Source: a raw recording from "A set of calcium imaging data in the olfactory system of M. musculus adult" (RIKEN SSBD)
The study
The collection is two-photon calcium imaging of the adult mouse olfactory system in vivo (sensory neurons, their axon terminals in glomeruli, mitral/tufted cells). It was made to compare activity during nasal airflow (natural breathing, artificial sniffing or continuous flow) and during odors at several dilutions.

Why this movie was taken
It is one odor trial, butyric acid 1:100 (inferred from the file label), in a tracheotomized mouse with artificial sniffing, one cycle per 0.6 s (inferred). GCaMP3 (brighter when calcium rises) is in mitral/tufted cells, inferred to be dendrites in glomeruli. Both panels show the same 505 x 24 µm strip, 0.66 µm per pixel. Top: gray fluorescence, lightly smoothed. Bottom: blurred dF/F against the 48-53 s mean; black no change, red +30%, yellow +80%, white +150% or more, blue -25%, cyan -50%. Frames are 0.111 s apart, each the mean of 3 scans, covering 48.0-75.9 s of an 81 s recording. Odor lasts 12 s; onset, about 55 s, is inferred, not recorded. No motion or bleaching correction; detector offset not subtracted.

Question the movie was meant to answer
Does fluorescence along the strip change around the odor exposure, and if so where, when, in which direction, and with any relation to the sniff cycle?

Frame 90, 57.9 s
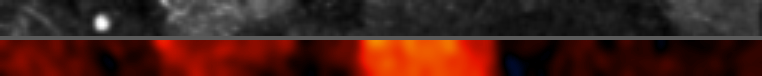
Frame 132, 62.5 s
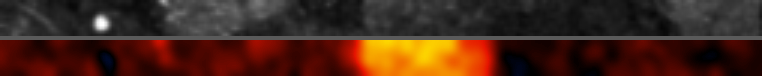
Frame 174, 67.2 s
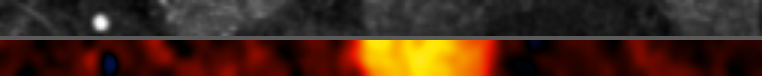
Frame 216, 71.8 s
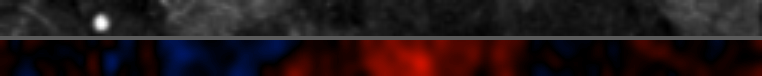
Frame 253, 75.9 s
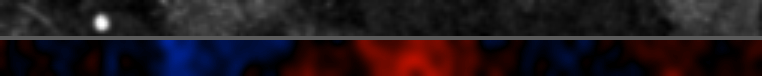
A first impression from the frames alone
Processes respond most strongly when odor ends. The processes sit only slightly above their mean during odor, then brighten strongly at 67.9 s, remain raised at 68.7 s as an oblique band following their shape, and are back near the mean by 69.5 s. This happens as the odor glomerulus collapses. Earlier notes give about 21% here and 14-24% in the other trials. During odor the same processes pulse half a cycle away from the odor glomerulus, so one mechanism, such as inhibition tied to odor-driven activity, could explain both the opposed phase and the rebound. A flow or pressure step at the valve is the main rival.

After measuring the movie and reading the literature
A nerve process answers when odor ends
In one spot of one mouse's olfactory bulb, a thin nerve-cell process glows only a little while a smell is present but peaks about two to three times higher for about a second when the smell stops, in four of four recorded trials; why is untested.

What could not be tested comes first. No clean-air valve closure, other odor duration, dilution series, nasal pressure trace or cell label is available, so the cause of this response is open.

What is seen is solid for one process area in one field, in four of four trials. A thin oblique process left of the compact body is weakly brighter during butyric acid and flares as odor ends. On the process the odor mean is 7.5-9.9% and the offset peak 21-34%, 1.6-1.9 times the largest single-sniff peak during odor, lasting about two sniff cycles. The offset map traces the visible process, with between-trial correlations of 0.89-0.97. It also appears in the gray panel, so colour blurring did not create it; averaging three scans cannot create a one-second rise. In-plane drift persists after the signal has gone; focus shift cannot be tested directly in one plane.

The rise follows odor-glomerulus onset by 11.98-12.08 s even though onset moves by 0.27 s between trials. It is tied to the odor pulse, not trial start, although a fixed delay from odor onset cannot be separated from odor end.

During odor the process runs opposite to the odor glomerulus in 16/16 cycles per trial in colour and 14-16 of 16 in raw gray. This makes release from inhibition attractive, but several measurements go against it as a complete account. Activity in odor is above baseline. The onset dip is within about one SD in most trials in colour; it is larger in background-subtracted gray, where rising background could produce it. A linear inhibition model fitted during odor predicts 6-8% at offset where 18-26% occurs, and 13-14% when fitted to everything. Intrinsic rebound or another input would be needed.

The rivals remain alive. Receptors recovering as odor clears could give the same flare; matched glomerular signal gives -4 to +2% at onset and 8-34% at offset, which rejects only simple tuning. A valve step is less likely, since nothing fast happens at onset. But the process has a weak airflow rhythm before odor, and the airflow-following first glomerulus gains 2-6% for one cycle after offset in 4/4 trials.

Offset responses in M/T dendrites are known: PMC13066794 is nearest and proposes released inhibition. Mitral OFF responses are mentioned in PMC4219419, and duration-tested juxtaglomerular ones are in PMC3578271. The source paper was not found. What is left is the pairing of opposed sniff phase with a dominant offset response in one process: a lead, not a rule.

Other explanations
(1) Falling concentration: receptors suppressed or adapted at 1:100 that fire as odor clears. At matched odor-glomerulus signal (20-35%) the process is -3.7 to +2.0% at onset but 8-34% at offset, 4/4 trials. This rejects simple tuning to that signal, not slow receptor suppression and recovery; calcium decay also weakens the match. About 0.25. 
(2) Valve flow/pressure step. Against: no fast response at odor onset; the first glomerulus, the strongest airflow follower, keeps pulsing. For: the process does have a weak pre-odor airflow rhythm (0.6-1.5%, above other frequencies at 0.2-0.35%) at nearly its odor-period phase, and the first glomerulus shows a small bump in the first cycle after the drop (+2 to +6% over late-odor cycle means, 4/4). About 0.15, not excluded. 
(3) Fixed delay from odor onset: offset is always 12 s later, so r = 0.99 cannot separate these. A clock locked to trial start is contradicted by the 0.27 s shift. About 0.05. 
(4) Central feedback, or an interneuron process rather than M/T: no test available; about 0.05. 
(5) Drift, bleed-through, display: disfavored.

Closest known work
Nearest: PMC13066794 (passages opened): mouse two-photon imaging of M/T glomerular dendrites; OFF responses in glomeruli distinct from ON ones, anticorrelated, suggested to come from release of odor-evoked inhibition. Same core result. Differs: awake, GCaMP6f, 5 s odor, longer-lasting patterns; the passages found by searching sniff, respiration, inhalation and airflow show no sniff-cycle analysis. 
PMC3578271 (opened): juxtaglomerular OFF responses verified with three odor durations. Differs: interneurons, synthetic dye. 
PMC4219419 (opened): mitral cells occasionally, glomerular-layer interneurons rarely, external tufted cells never in almost 1000 pairs show OFF responses. 
PMC3610170 (opened): awake sniff bursts can give apparent offset responses; unlikely here with artificial sniffing. 
PMC8059884 (opened): M/T suppression nearly always accompanied by reduced glutamate input, which speaks against purely lateral inhibition. 
PMC6597857 (opened): inhalation-linked suppression in M/T cells is infrequent. 
PMC5719977, PMC4672005 (opened): no offset response in the passages found. 
Left as new: only the pairing of opposed sniff phase with a dominant offset response in one process.

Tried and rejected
In-plane motion: drift persists after the signal is gone. Bleed-through or general brightening: odor glomerulus and dark right area fall while the process rises. An ordinary sniff pulse: offset peak 5.5-10 SD above per-sniff maxima. Low-passed excitation alone: no overshoot. Linear inhibition as the full account: under-predicts. Static tuning to odor-glomerulus signal: strong hysteresis, 4/4. Onset dip as proof of inhibition: colour and raw measures disagree. Claim that the process ignores airflow: rejected, a weak rhythm is present. Side finding, not pursued: the dark area at columns 500-620 loses much of its sniff rhythm after offset (SD 0.75-1.5 v 2.4-2.9%).

